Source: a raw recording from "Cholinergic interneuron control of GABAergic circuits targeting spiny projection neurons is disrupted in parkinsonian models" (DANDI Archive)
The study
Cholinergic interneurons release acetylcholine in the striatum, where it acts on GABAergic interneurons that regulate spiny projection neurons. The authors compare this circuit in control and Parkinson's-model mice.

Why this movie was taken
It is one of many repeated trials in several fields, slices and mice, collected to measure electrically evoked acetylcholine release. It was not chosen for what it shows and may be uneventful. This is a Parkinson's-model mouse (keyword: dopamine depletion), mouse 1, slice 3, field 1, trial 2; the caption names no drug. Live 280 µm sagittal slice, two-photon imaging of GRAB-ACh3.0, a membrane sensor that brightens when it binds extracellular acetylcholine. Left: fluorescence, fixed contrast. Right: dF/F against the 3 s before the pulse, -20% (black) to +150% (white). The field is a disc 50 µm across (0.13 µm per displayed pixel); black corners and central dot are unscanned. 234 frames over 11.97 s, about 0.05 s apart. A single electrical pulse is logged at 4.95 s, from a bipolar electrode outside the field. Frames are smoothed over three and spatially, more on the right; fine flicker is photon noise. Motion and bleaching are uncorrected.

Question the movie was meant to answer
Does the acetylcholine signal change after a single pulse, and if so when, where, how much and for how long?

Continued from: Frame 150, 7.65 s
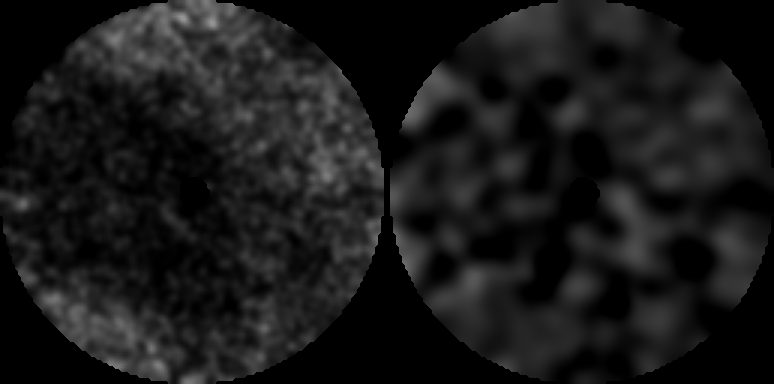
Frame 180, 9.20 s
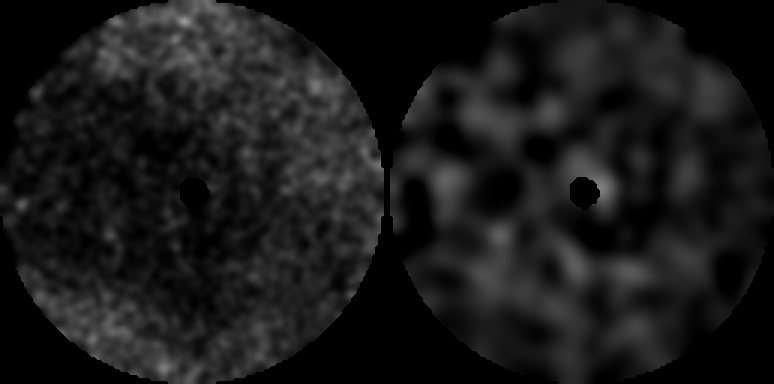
Acetylcholine signalling has returned to its pre-pulse level by about 3 s after the pulse and stays there through 4.2 s. GRAB-ACh3.0 averages between zero and about 2% below its baseline across the upper, far and lower neuropil, so no tail can be told from the flicker. The different decline times seen earlier have left no lasting difference between regions. Most evoked acetylcholine has probably been cleared and most sensor has released it; the slight undershoot continues the slow fall already present before the pulse, so bleaching explains it better than reduced tonic acetylcholine.

The neuropil shows neither a second rise nor a sustained fall beyond that drift. One pulse therefore triggered no detectable later field-wide release and no loss of tonic acetylcholine large enough to register. Scattered pacemaking by cholinergic interneurons would remain invisible here.

Patches in the sensor-poor zone and around the unscanned centre, including the one at 9.20 s, change place between sampled moments and fit low-photon noise rather than local release.

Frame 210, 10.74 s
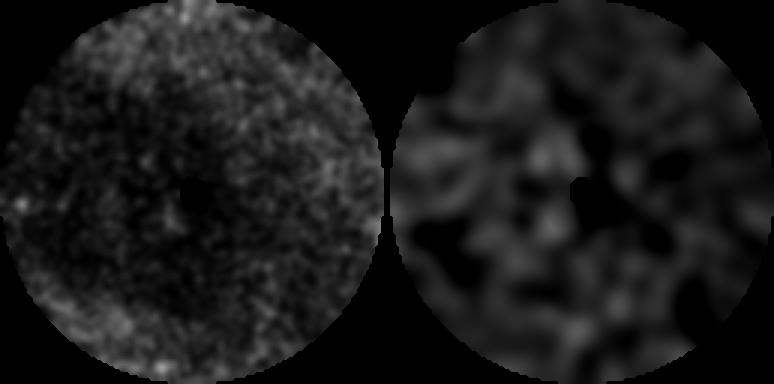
Acetylcholine signalling stays at its pre-pulse level through 5.8 s after the pulse, so the evoked response is over. GRAB-ACh3.0 averages about 1 to 2% below baseline across the sensor-rich neuropil, a small offset that fits the mild bleaching seen from the start, with no second rise. Cholinergic axons therefore show no delayed synchronous discharge, and any change in tonic acetylcholine is too small to register. Asynchronous pacemaking probably continues unseen, and bleaching could still cancel a small residue of bound sensor.

Within the sensor-poor zone, a crescent at 9.97 s and a ring about 10 µm across at 10.48 s briefly exceed baseline. The ring is soma-sized, but it has no clear counterpart in raw fluorescence and is gone at 10.74 s, so photon noise explains it better than acetylcholine at a cell's membrane. The short streak there and the bright point near the scan edge stay in place, as do the neuropil borders, so drift has not obviously produced this return to baseline.

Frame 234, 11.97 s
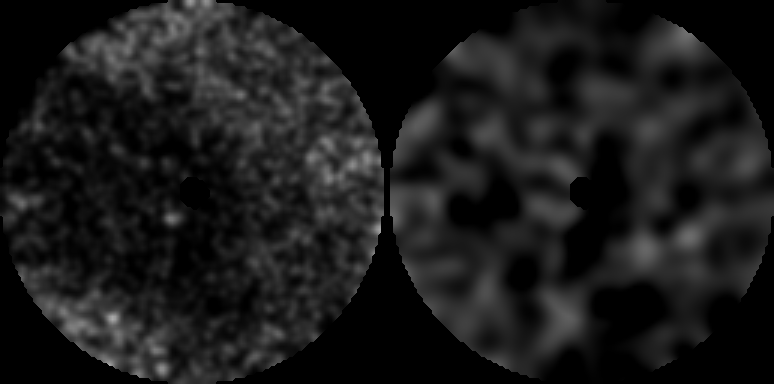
Acetylcholine signalling stays at its pre-pulse level to the end of the recording, 7 s after the pulse. GRAB-ACh3.0 flickers around a level about 2% below baseline in the sensor-rich neuropil, in line with slight bleaching, with no renewed release. Patches in the sensor-poor zone change place at each sampled moment and fit photon noise. The bright point near the scan edge dims after 11.35 s but is bright again at the end, within its usual flicker, so it remains a fixed structure.

Overall, one pulse evoked a single, near-synchronous acetylcholine transient across the neuropil. It appeared within about a frame, peaked by roughly 80 ms near +130% averaged over the neuropil, fell by half about 0.2 s after the peak, and faded over about 3 s. One thin process in the lower neuropil brightened again from about 5.5 to 6.2 s, perhaps from local release. Brief release, diffusion, hydrolysis by acetylcholinesterase and sensor unbinding probably explain the main course. Without matched control mice, this trial cannot show whether dopamine loss altered it.

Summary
Cholinergic interneuron axons release acetylcholine throughout the striatal neuropil, where diffusion and acetylcholinesterase clear it. Before the pulse, GRAB-ACh3.0 showed no coordinated release, though steady release or scattered pacemaking would go unseen. From 4.93 s, in the frame containing the 4.95 s pulse, acetylcholine rose across much of the sensor-rich neuropil. By 4.98 s it covered nearly all of it, and around 5.03 s it peaked near +130% on average, passing the +150% display limit in places. Regions on both sides of the sensor-poor zone responded together, favouring near-synchronous release from many axonal sites over spread from one source. Net decay began by 5.09 s. The neuropil fell to about +64% at 5.24 s, +34% at 5.45 s, +18% at 6.11 s and within a few per cent of baseline by about 7.65 s. This course is roughly described by a fast component of about 0.15 s and a slower one of about 0.9 s. The early fall probably reflects brief release and clearance; inhibiting acetylcholinesterase in striatal slices prolongs such signals (PMC13449880). The tail probably reflects sensor unbinding, with some residual transmitter possible. No second field-wide release followed.

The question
Yes: one pulse evoked one field-wide acetylcholine transient. It appeared at 4.93 s, filled the sensor-rich neuropil by 4.98 s, peaked near 5.03 s, halved by 5.24 s and faded over about 3 s. Averaged raw fluorescence, which hardly saturates, puts the peak near +130% in neuropil and about +55% in the sensor-poor zone, where the absolute gain was only about a sixth as large. This trial answers whether, where, how much and roughly how long; only the brightest patches on the ratio map have hidden peaks. Smoothing limits exact latency, and mild uncorrected bleaching limits the tail's end. Key frames are 4.93 to 5.24 s, with 6.11 and 7.65 s showing recovery. One control recording of the study peaked near +75% and halved in a similar 0.21 s, but single trials in different fields cannot show a disease effect.

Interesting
First, the sensor-poor zone stayed sharply bounded and never filled in. It could be a fibre bundle or clustered cell bodies; low sensor there means acetylcholine itself could still enter. I am confident of the boundary, not its identity. Myelin and cell-body labels with a z-stack would test this.

Second, the response differed between regions. The far side peaked lower, near +100%, with one patch at only about +60% despite ordinary resting brightness. Neuropil below the sensor-poor zone peaked no higher than the upper neuropil but halved slightly later, about 0.32 against 0.27 s after the pulse. Local release density, clearance or sensor properties could explain this. Confidence is moderate for the weak far side and low for the delay; repeated trials, saturating acetylcholine and labelled cholinergic axons would separate them. The centre-first brightening at 4.93 s is not such a difference: four other recordings, one from a control mouse, show it too, so scan order probably explains it.

Third, a thin streak about 6 µm long in the lower neuropil brightened again during the tail, to about +80% near 5.96 s while its surroundings were near +30%, and fell back by about 6.3 s. Asynchronous release along one sensor-bearing process is plausible, and sideways drift is excluded, but a local focus change or a chance fluctuation is not. Confidence is low to moderate; repeating the trial at the same site, with a second, acetylcholine-insensitive label, would test it.

